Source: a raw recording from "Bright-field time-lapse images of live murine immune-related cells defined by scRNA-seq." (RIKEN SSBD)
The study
Single live mouse cells were filmed, then isolated by an automated cell picker and profiled by single-cell RNA sequencing, which gave each cell its type. One set covers three cell lines (T cell, leukemia, hematopoietic progenitor); the other covers primary blood CD4+ T, CD8+ T and B cells.

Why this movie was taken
It is one of many recordings pairing a cell's images with its sequencing-defined type, and was not chosen for any event. It shows one cell typed as the leukemia line, from the three-line set, imaged as a mixture (inferred from the file name). No treatment or control is recorded; medium, temperature and substrate are unknown. Greyscale bright field, Nikon Ti2-E, 20x objective, one focal plane, no reporter: brightness is optical contrast and depends on focus. 30 frames, 1 min apart, 0 to 29 min. The field is a 32 x 32 µm crop, enlarged 4x (0.08 µm per pixel as shown), with fixed contrast and no frame averaging. The crop appears re-centred on the cell in each frame (inferred), so travel across the dish cannot be read. Any other cell in view is of unknown type.

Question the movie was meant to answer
None is stated for this file; what do the cell's outline, shape and internal texture do, if anything, over 29 min?

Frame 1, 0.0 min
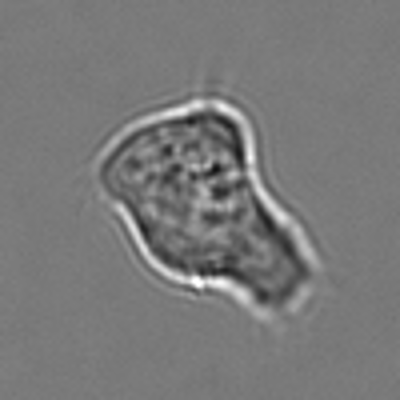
This is a single living mouse leukemia-line cell, typed afterwards by its RNA. Beneath its membrane, a contractile actin-myosin cortex tends to round the cell up, while local actin assembly or cortical weakening pushes out lamellae, lobes or blebs. In other leukocytes, the balance between these forces, together with microtubules and any adhesion to the substrate, sets up a front and a rear and lets the cell crawl. Nucleus, mitochondria and vesicles share the interior. With no treatment recorded, the film probes spontaneous behaviour: whether outline and internal texture hold steady or remodel within half an hour.

At the start the cell is strongly asymmetric, so its cortex is not under the uniform tension that would make it a sphere. A broad body about 12 µm across narrows into a blunt extension, giving a total length of roughly 20 µm. The continuous edge and lack of obvious blebs or fragmentation suggest an intact cell. The granules are densest in the broad body, whereas the extension is smoother, probably because cortex-rich cytoplasm fills it and larger organelles are scarcer there. The nucleus cannot be outlined with confidence. The extension could be a leading protrusion or a trailing uropod; one frame cannot say which, nor whether the cell is migrating.

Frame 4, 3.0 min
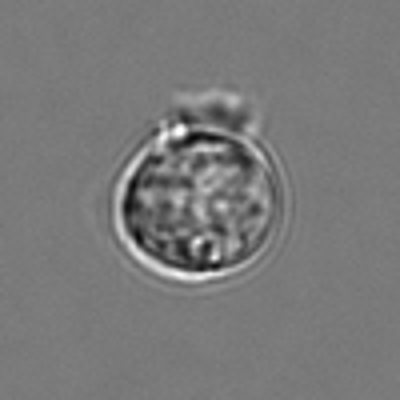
The cell is crawling, and it reverses direction within these three minutes. Although the crop follows the cell, the fixed texture of the background shows its travel. From 0 to 2 min it moves about 6 µm toward the side of the blunt extension. That extension is not so much withdrawn as filled, because by 1 min a compact body covers the same ground. A small lobe swells at the leading corner at 2 min, while a thin, out-of-focus stalk trails from the opposite corner, probably a retraction fibre.

By 3 min the cell has moved about 8 µm back toward the stalk. The old leading end has drawn in, the body looks nearly circular, about 12-13 µm across, and an irregular, blurred flap stands on the stalk side, probably a new ruffle. Actomyosin contraction of the old front, with the cortex yielding at the tethered end, could do this, as could elastic recoil of the tether. Some of the roundness may be tilt. Granules rearrange throughout, but no condensed chromosomes or fragmentation suggest mitotic or apoptotic rounding.

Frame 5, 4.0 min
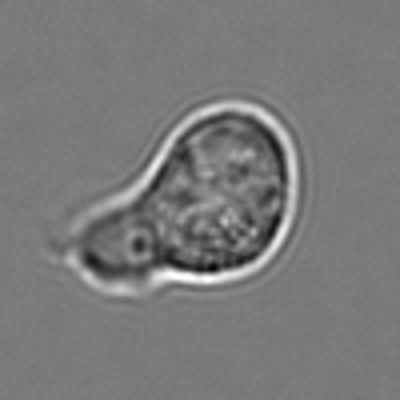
The cell pushes out a blunt lobe within one minute and is overtly polarised again: the broad body, still about 12 µm across, narrows into the lobe for a total length near 20 µm. The body itself hardly moves over the dish, while the lobe covers roughly 8 µm of ground that was empty at 3 min. This favours real extension over a change of view, probably with tension around the neck and body while cytoplasm fills a more yielding patch of cortex.

The lobe does not grow from the earlier flap, which stood roughly 110° away round the outline and is now gone, unless the cell also turned in place. The lobe is smoother than the granule-rich body, but a ringed structure, perhaps a vacuole or lipid droplet, sits near its base, so organelles can enter it. A faint tuft at the tip could be a small ruffle or a retraction remnant. The body has not yet followed the lobe, so front and rear are still unassigned.

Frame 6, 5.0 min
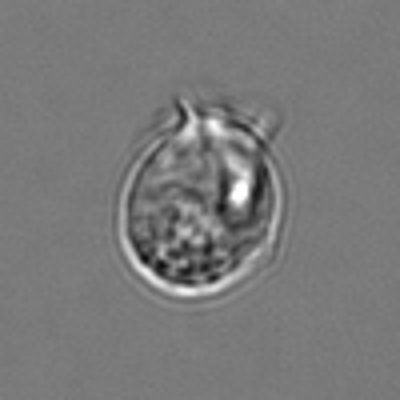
The cell abandons its new lobe and shifts the opposite way, so that lobe never became a lasting front. The lobe end draws in by about 8-9 µm within a minute and the far side of the body advances about 4 µm, leaving a nearly round outline about 13 µm across. Cortical tension probably emptied the lobe while another pole gained ground.

That advancing pole carries a short, sharp spike and faint, out-of-focus flaps, probably actin-supported ruffles. A bright, elongated feature with a dark U-shaped border, roughly 4 by 6 µm, lies inside the outline just behind them. It could be a membrane fold, an overlying flap focusing light like a small lens, or a large vacuole. It sits on the flank away from the lost lobe, so it is less likely to be that lobe swung over the body. Granules crowd the other pole, leaving smoother cytoplasm or perhaps nucleus between, so the cell keeps an internal axis although its outline is round. The outline remains continuous, with no sign of lysis.

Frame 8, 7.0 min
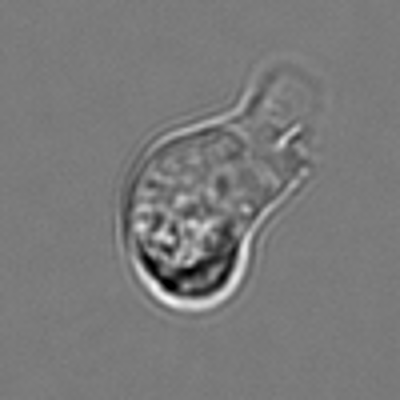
The cell polarises again by remodelling the spiky pole that has just gained ground, while its body nearly stops, moving only about 1 µm per minute. The flap-bearing pole of 5 min becomes a broad, ragged end at 6 min with a straight spike about 4 µm long, perhaps a ruffle seen edge-on, and a very faint veil already reaches a few micrometres beyond. By 7 min a pale, blurred lobe occupies that side, taking the cell to about 21 µm. Thin membrane probably advances first, driven by branched actin, and cytoplasm follows.

Meanwhile the opposite, granule-packed pole narrows to about 9 µm and a waist forms on one side. Actomyosin contraction there could be driving cytoplasm toward the lobe. Tilt may contribute, but a rigid cell turning would not easily explain the ragged stage. The bright feature of 5 min is gone within a minute, making a lasting vacuole less likely than a fold or overlapping flap.

The lobe lies on the side toward which the cell last moved, so it is now the better candidate for a front, with granules behind.

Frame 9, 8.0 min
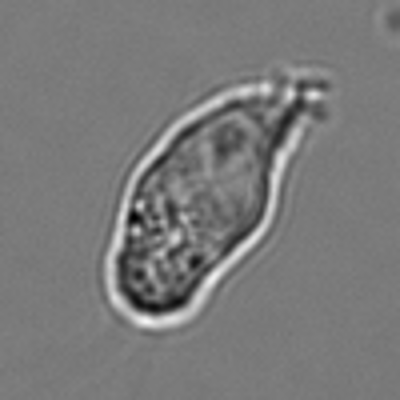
The cell starts to crawl toward its lobe-bearing pole, which is therefore the front. Within a minute its centre moves about 6 µm that way: the leading end gains roughly 8-9 µm while the rear follows by only about 3 µm, so the cell draws out into a spindle about 24 µm long. The pale lobe gives way to a narrow tip ending in a small tuft. The cytoplasm has probably moved up into the lobe's ground while its thin edge folded or collapsed, although a lobe turning edge-on would also look narrow. The outline is sharp almost all round, and both ends shift over the dish, so tilt alone cannot explain the elongation.

The granule-packed rear narrows further, to roughly 7-8 µm, consistent with cortical contraction squeezing contents forward. A smooth region bounded by a faint arc fills the wider leading half, perhaps the nucleus, with organelles packed behind it. Fast amoeboid leukocytes usually carry the nucleus forward, with centrosome and organelles behind (PMC12307229). A faint strand trails off the rear, perhaps a retraction fibre.

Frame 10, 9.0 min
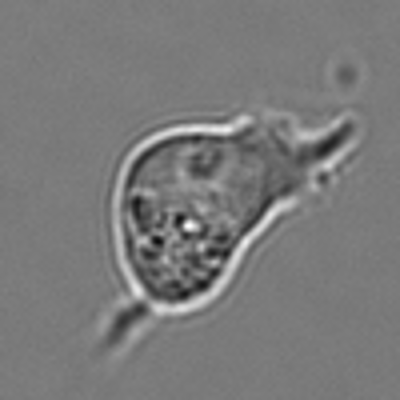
The cell keeps crawling toward its tufted end, moving another 5-6 µm, and shortens because its rear is now catching up with the front. The tuft becomes a ragged, blurred base with a finger about 5 µm long pointing roughly along the line of travel, probably actin-supported or a fold seen edge-on.

At the granule-packed pole a blurred stalk of similar length now trails behind, lying back along the ground the cell has just left and in line with the faint strand of 8 min. This fits a retraction fibre or membrane tether spun out from the rear rather than a second protrusive front, although its attachment to the dish is not itself seen.

The granule-rich half broadens again, so the squeeze inferred at 8 min has probably eased as the rear detached and moved up. Granules stay at the trailing pole despite reshuffling. The smooth leading half keeps its arc and a dark, ring-like patch about 2-3 µm across, perhaps a nucleolus, which modestly strengthens the nuclear reading.

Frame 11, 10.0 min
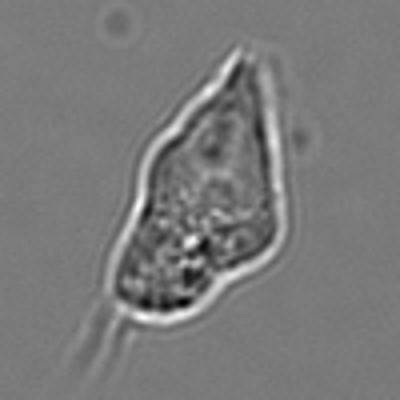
The cell makes a third forward step of about 6 µm, with the ragged base and finger giving way to a leading, tapering, smooth-sided cone. Front and rear advance by about 7 and 5-6 µm, so the change from roughly 17 to 22 µm in body length comes partly from the main cytoplasm filling out the former finger. In three minutes the cell has travelled about 17 µm in one direction, its steadiest run so far.

At the granule-packed pole, the stalk persists at the same corner and now reads at least 6-7 µm, fading out of focus along the path behind. A thin process that lengthens as the cell moves away from it is what a retraction fibre or membrane tether would do, so this end is the rear. The attachment point cannot be seen, and refocusing could exaggerate the growth.

Indentations on both flanks narrow the granule-rich end to about 8-9 µm, so contraction there has probably resumed and may help push contents forward. Some granules now reach mid-cell, but the darkest still line the rear. The smooth half has several faint dark patches, so the single nucleolus suggested earlier is uncertain.

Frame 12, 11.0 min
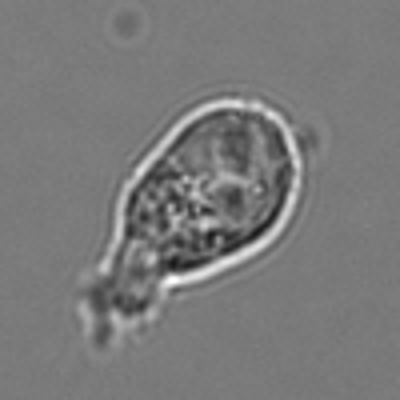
The cell stops advancing. Its centre moves only about 1 µm, the leading cone draws back about 3 µm into a smooth dome, and new material fills the trailing end. The former rear is now a short neck with a knobbly, blurred clump beyond it. The main body is about 17 by 12-13 µm, and the neck and clump add roughly 7 µm. Cortical tension has probably risen around the old front while the cortex at the tethered end gives way or folds.

The clump lies on the ground where the first several micrometres of the stalk lay a minute ago. Cytoplasm or blebs could have pushed out along the tether, or the tether could have released and recoiled into folded membrane; part of it may simply have left focus. Pausing with the front withdrawn and the rear swelling is what an early reversal would look like, but the cell has not yet moved that way.

Granules no longer line the extreme end; most crowd ahead of the neck. The smooth half keeps a bright arc and a dark patch about 2 µm wide, still compatible with a nucleus.

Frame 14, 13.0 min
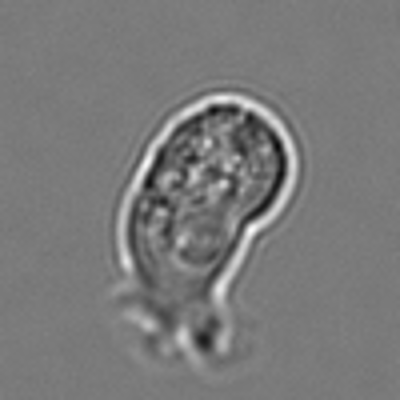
The cell reverses and crawls back the way it came, with its former tail leading. It moves about 5 µm in the first minute and about 10 µm in the second, retracing much of its earlier path along the line of the trailing stalk. By 12 min the neck and knobbly clump are replaced by a blunt, smooth column about 5 µm wide. By 13 min this end is roughly 7-8 µm across and frays into fingers and blurred flaps. Probably the cortex there relaxed and cytoplasm entered, actin ruffles then formed at the tip, and tension at the old front pushed contents across, as the sharp notch in one flank suggests. A tether pulling the cell back could add to the motion.

Granules stay out of the column at 12 min, with the dome still smooth, but fill the dome a minute later, so they again trail the direction of travel. Overtaking by the nucleus or rolling of the cell between frames could do this. A ring about 4-5 µm wide now lies toward the ragged end. It recalls the ringed structure at 4 min and could be a vacuole, membrane fold or nuclear lobe, so the nuclear position is uncertain.

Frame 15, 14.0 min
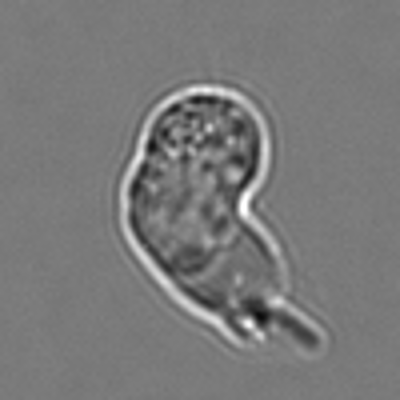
The cell keeps crawling with its ragged end leading, moving another 9-10 µm in a minute, so the polarity reversal has taken hold. The trailing, granule-filled dome shrinks from about 13 to 10 µm across while the leading half widens and bends away. The flank notch deepens and a shallow dent appears opposite it, consistent with actomyosin tightening around a waist and driving contents forward, although bending or rolling could deepen the notch too.

The blurred flaps resolve into a straight, blunt finger about 5 µm long and a pointed edge beside it, probably actin-supported protrusions or folds now nearer focus.

The interior sorts into granules packed in the trailing dome, a mottled middle region with dark patches, and clear cytoplasm behind the ragged tip. A curved border separates the last two, where the ring lay at 13 min. The ring was therefore more likely the near edge of a nucleus than a vacuole. That would place the nucleus ahead of the organelles in the direction of travel, the usual order in fast amoeboid leukocytes (PMC12307229).

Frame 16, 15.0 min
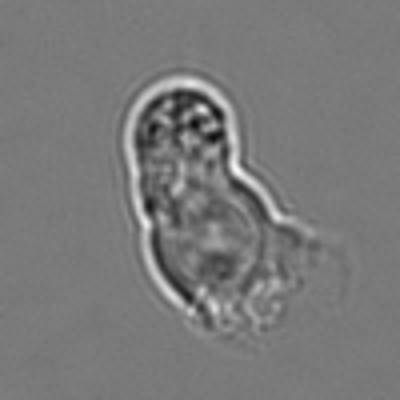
The cell crawls a further 8 µm and turns about 40° toward the side where its finger stood, while its leading end spreads into a broad, thin, ruffled fringe. Its front-rear layout is the clearest so far. The straight finger and pointed edge of 14 min are replaced within a minute by knobbly folds and a faint veil reaching a few micrometres beyond them. Probably branched actin is now pushing membrane out along a wide edge, although collapsing fingers or ruffles lifted out of focus would look similar. Since turning back at 11 min the cell has covered about 27 µm, longer than its own length.

The trailing granule-filled dome shrinks from about 10 to 8-9 µm across, and its deep notch opens into a shallow shoulder nearer that pole. Cortical tension may have shifted rearward as cytoplasm moved forward, though unbending alone could flatten the notch.

A smooth, rounded compartment about 7 µm wide now shows a curved border and a dark patch, perhaps a nucleolus. This strengthens the nuclear reading, with the nucleus close behind the fringe and the granules at the rear.

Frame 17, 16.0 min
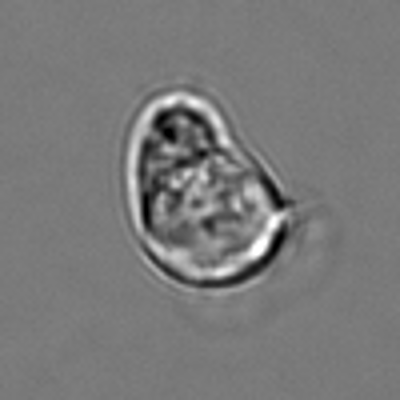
The cell's run stalls: the front draws back about 4-5 µm while the rear stays where it was on the dish. The cell shortens from roughly 20 to 15-16 µm and its ragged fringe gives way to a smooth, rounded end about 13 µm wide, with a narrow pole opposite. Cortical tension has probably drawn the folds in as their actin disassembled, while cytoplasm filled the broad end. The loss may be only partial: a faint veil still reaches about 3-4 µm beyond the new edge, and a small pointed corner with a wisp sits where the fringe met the flank. The broad end's edge contrast is also reversed relative to the other pole, suggesting that it has tilted or moved to a different height, so some of the ruffling may simply be out of focus.

The dark granules still cap the narrow rear, but coarse texture now extends into the broad half and the nuclear border disappears from view. Organelles moving forward or overlapping the nucleus could do this. The pear-shaped axis survives, but the broad ruffled front did not persist as a clear structure.

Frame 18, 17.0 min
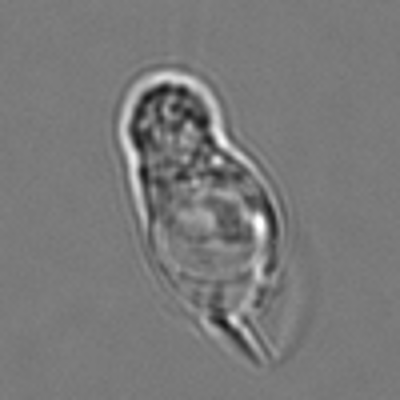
The cell re-extends its front by about 7 µm while its rear again stays put on the dish, so the compact pear of 16 min was a brief pause or tilt rather than lost polarity. Its length returns from about 15-16 to 20 µm, but its centre moves only about 2 µm: it is stretching more than travelling, as if the rear were held. The broad half slims from about 13 to 10-11 µm, while the granule-packed rear becomes a knob about 7-8 µm wide behind a shallow neck. Actomyosin tension around that neck is probably pushing contents forward, though coming back into focus may exaggerate the change.

The smooth end tapers into a straight, blunt finger about 5 µm long. A faint arc runs from near its tip back to the flank, so the finger may be the thickened or folded edge of a thin membrane sheet.

A rounded compartment about 7-8 µm wide reappears with curved borders and dark patches, and granules stop sharply behind it. This again supports a nucleus ahead of the organelles, which must have been overlapped or defocused a minute ago.

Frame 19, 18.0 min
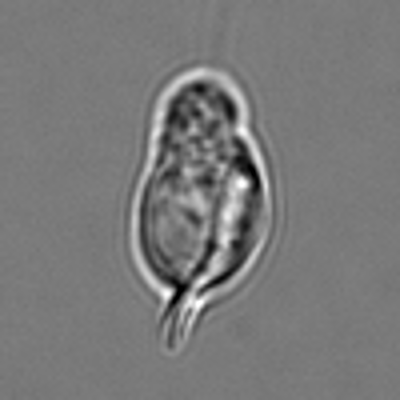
The cell lurches about 10 µm toward its smooth end within a minute, front and rear together, as if the held rear had let go. Its main body shortens from about 20 to 18 µm, which fits stored tension being released. It heads somewhat away from the flank that carried the sheet at 17 min, and that thin membrane probably folds back along the same flank. The faint arc is gone. In its place, a smooth side lobe with a sharp edge lies against the body, divided from it by a bright, dark-bordered cleft that runs from the base of the finger toward the neck. Cytoplasm filling that flank, or the whole cell rolling, could look similar. The straight finger becomes a curved, tapering bundle of parallel edges about 5 µm long, more like pleated membrane than a single stiff spike.

The presumed nucleus, still with a dark patch, looks narrower at about 5-6 µm, either squeezed or partly overlapped by the fold. Granules still fill the 7 µm knob behind the neck. Very faint strands trail from that knob over the ground just crossed, probably out-of-focus retraction fibres, confirming it as the rear.

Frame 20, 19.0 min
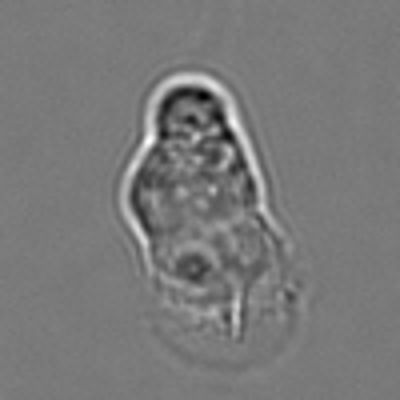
The cell slips back about 4 µm toward its rear while its folded front opens into a broad, thin lamella, the clearest sheet-like protrusion so far. The side lobe and cleft of 18 min disappear, and a faint, curved veil about 12 µm wide now reaches roughly 5 µm beyond the thicker cytoplasm, for a total length near 23-24 µm. The veil's margin lies no farther out over the dish than the pleated bundle's tip did a minute ago. So existing folded membrane probably unfurled as the body drew back from it, with branched actin perhaps holding its edge; the sheet swinging nearer focus could contribute. Elastic tethers at the rear could have pulled the body back. The pleated bundle is replaced by one straight rib about 5 µm long lying within the veil, which favours a fold or actin bundle in a sheet over a free finger.

The rear knob narrows slightly to about 6 µm, consistent with sustained contraction at the neck, and the faint strands beyond it are almost gone. The presumed nuclear border is lost, and a dark spot in a pale ring, about 3-5 µm across, sits at the lamella's base. It could be a vacuole, macropinosome or defocused fold, so nuclear position is again uncertain.

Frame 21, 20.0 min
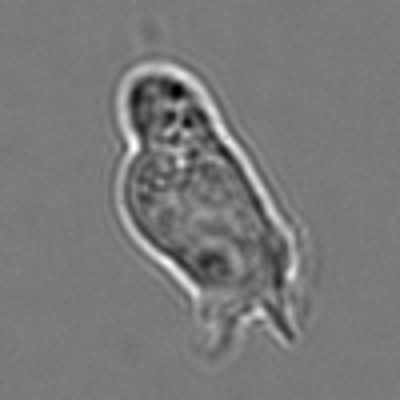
The cell moves about 8 µm, mostly sideways toward the flank where veil remains, and loses its broad lamella within the same minute. In place of the curved veil, a straight spike about 4 µm long and a blurred, bent process of similar length flank a concave bay. The sheet's actin probably disassembled and its middle drew back or folded, leaving its stiffer ribs standing, although a sheet turning edge-on would look similar. A faint strip of veil still runs along the leading flank, so the loss may be partial and that strip may have helped steer the move.

The main body straightens and slims to about 10 µm, and the neck's indentation sharpens on one side while the other flank stays straight. Contraction there may be lopsided, or the cell may simply be bending. Granules still fill the knob, and a few lie just ahead of the neck.

A smooth region with a faint curved rear border reappears ahead of them, probably the nucleus again. The dark spot and its pale ring persist near the ragged end, making a fleeting fold less likely; it could be a nucleolus or a vacuole.

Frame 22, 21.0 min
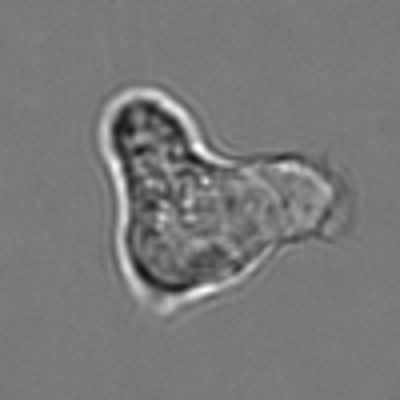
The cell splits protrusion from travel: its body still moves nearly 8 µm along the old axis while a new lobe grows out roughly at a right angle, giving a three-cornered outline. The spike and bent process of 20 min are gone. The smooth lobe, about 6-7 µm wide, extends some 8 µm sideways, fringed by a thin veil and short spikes. Probably actin assembly took over on the flank that kept a strip of veil, and cytoplasm followed. The old front end is blunted but has not drawn in; it gains a few micrometres over the dish, so the lobe is an added front rather than the old end bent round. The dark spot, if it is the same one, stays beside the old corner. The lobe's dark, thin edge suggests it is thinner or at another height.

The granule-filled knob keeps its 6 µm width and is hauled forward by about 10 µm, consistent with contraction at the rear, although coarse granules now spread into mid-cell. A faint curved border at the lobe's base may be the nuclear edge or a membrane fold.

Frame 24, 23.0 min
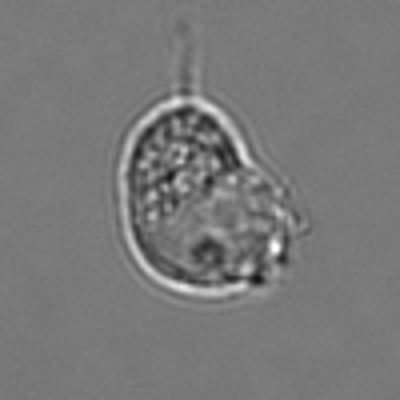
The cell carries its sideways front further, then withdraws it within a minute, and its body never follows. By 22 min the lobe has spread into a thin, fan-like lamella reaching about 9 µm beyond the body, for a span near 22 µm, while the cell drifts only about 3 µm along its older axis. By 23 min the fan has drawn back by about 6 µm, leaving an ovoid about 16 by 13 µm with knobbly folds and a short process where it stood. Probably its actin disassembled and tension drew the membrane into ruffles, though some sheet may be out of focus. A sheet that grips the substrate poorly would extend in this way without pulling the cell.

The granule-filled knob widens into a broad dome as its neck opens, so the rear too has relaxed. A blurred stalk at least 6 µm long projects from this pole over ground already crossed. Faint parallel lines at 22 min lie at nearly the same place on the dish, so it came toward focus rather than newly grew. That fits an anchored trailing tether and marks the rear.

The dark, ring-like patch persists in a smooth region with granules stopping at its border, favouring a nucleolus within a nucleus over a vacuole.

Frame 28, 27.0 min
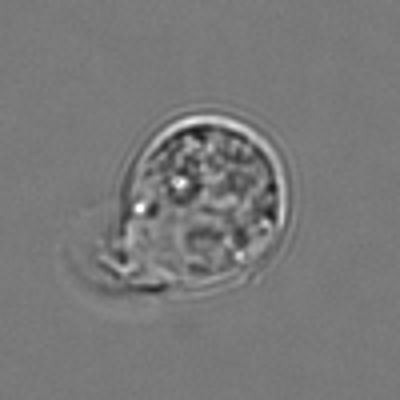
The cell reverses its polarity and its travel, then nearly stops and starts a new front. The old side front flattens into a smooth edge at 24 min while the trailing stalk gains a dark bulb at its base. By 25 min this granule-packed pole has opened into a ragged column about 8 µm wide, and the whole cell has moved about 8 µm that way, along the line of the stalk, as it did at 12-13 min. Its cortex probably relaxed and let cytoplasm in, while the opposite end drew in; recoil of the tether could help. The dark nucleolus-like patch stays in the opposite rounded end, arguing against a simple flip, so for once the granules are nearer the leading end than the presumed nucleus.

By 26 min the column is gone and the cell is nearly round, about 13 µm across, with short processes at two sites; the rear catching up, contraction or end-on tilting could explain this. Travel has fallen to about 2 µm per minute. At 27 min a thin, curved veil reaches about 5 µm from near one process, probably actin-driven lamella unfurling from basal folds. Granules lie mostly opposite it. A bright-centred dark ring among them could be a vacuole or lipid droplet.

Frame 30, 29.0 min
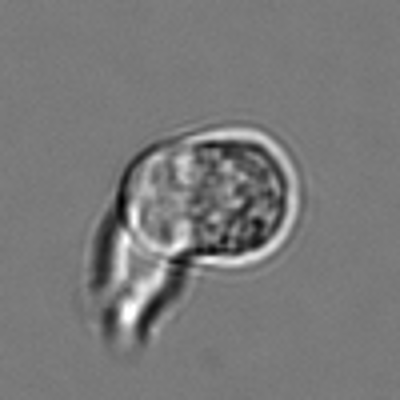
The cell builds its new front into a lamella, then within a minute replaces it with a thick, bent column, while the granule-filled dome hardly moves on the dish. Protrusion therefore continues without travel, perhaps because the new front has little grip. By 28 min a smooth lobe about 6-7 µm wide bulges from a notched neck, with short spikes and a faint veil reaching about 6 µm further. Branched actin probably drove the veil, while tension at the neck pushed contents into the lobe. By 29 min the veil is gone and the notch has eased. A blurred column about 8 µm long leaves the body at an angle, probably where a short, defocused process stood at 28 min; folding of the sheet or tilting could also produce it.

Granules stay in the opposite dome, stopping sharply at a smooth compartment with a curved border beside the column. This favours a nucleus between organelles and front, although a membrane fold could form that border.

The film ends with the cell still reshaping, without visible division or lysis, and only about 15 µm from its starting point. Its repeated runs and reversals largely cancelled, while granules usually, but not always, trailed.

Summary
This leukemia-line cell crawls in short runs, reversing repeatedly and remaking its front. Probably a contractile actomyosin cortex works against local actin assembly or cortical weakening; nothing is labelled, so those molecules are inferred. Although the crop follows the cell, fixed background texture shows its travel: a median of about 3 µm per minute, up to about 10.

The cell moved about 6 µm toward its first extension by 2 min, then turned back toward a thin trailing stalk. A lobe at 4 min was abandoned by 5. From 7 to 10 min it crawled about 17 µm, smooth end first, stretching to a spindle about 24 µm long at 8 min and drawing a stalk behind its granule-packed rear. It stalled at 11 min, reversed with its former tail leading, and covered about 27 µm by 15 min. After a pause at 16-17 min with the rear held, it lurched about 10 µm, slipped back about 4 µm as a lamella opened at 19 min, and moved on to 21. A sideways lamella at 21-22 min did not take the body with it. At 24-25 min the cell again reversed toward its stalk, by about 8 µm, then slowed, with a lamella at 28 and a column at 29 extending from an almost stationary dome. It ended only about 15 µm from its start. No division or lysis was visible.

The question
The movie answers this largely. Outline and shape remodel, often within a minute: compare the pear at 0 min, spindle at 8, notched cell at 14, lamella at 19 and round body with a bent column at 29. Much of this belongs to locomotion. Most of the larger steps run near the cell's long axis, and stalks trail over ground just crossed, which argues against passive drift. Internal texture usually sorts into a granule-rich trailing pole and a smoother compartment near the front (8, 14, 18, 29 min), with exceptions during reversals (12, 25 min). Still unclear are how much apparent rounding is tilt, whether the smooth compartment is the nucleus, and how the cell grips the dish. Two of three other recordings typed as this line also show mobile cells with fine trailing strands; the third stays nearly round and nearly still, so behaviour within the line varies.

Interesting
1. Granules usually trail and the presumed nucleus leads (7-10, 13-15, 17-21 min). This resembles fast amoeboid leukocytes, which position the nucleus forward with organelles behind (PMC12307229), and T cells, whose endo-lysosomes gather at the uropod and help control myosin activity (PMC13503823). Confidence is high for travel, moderate for the sorting and low for organelle identity. Nuclear and lysosomal dyes would test it.

2. The cell reversed three times toward the pole bearing its trailing stalk (2-3, 11-12, 24-25 min). In the last two the stalk's base thickened first. Tethers might pull the cell back, offer a gripped route, or simply mark an end whose cortex later yields. Confidence is high for the reversals, low on cause. Membrane labelling with laser cutting of tethers should reduce reversals if tethers drive them.

3. Protrusion and travel are loosely coupled: broad sheets at 19, 22 and 28 min lasted about a minute and were not followed by the body, whereas some fast steps had only fingers or ragged tips in front (12-14, 17-18 min). Weak adhesion of the sheets, or propulsion by rear and waist contraction, could explain this. Confidence is moderate, because folding and defocus hide sheets. Live actin and myosin imaging in 3D, on adhesive and non-adhesive surfaces, with Arp2/3 or ROCK inhibition, could separate these.

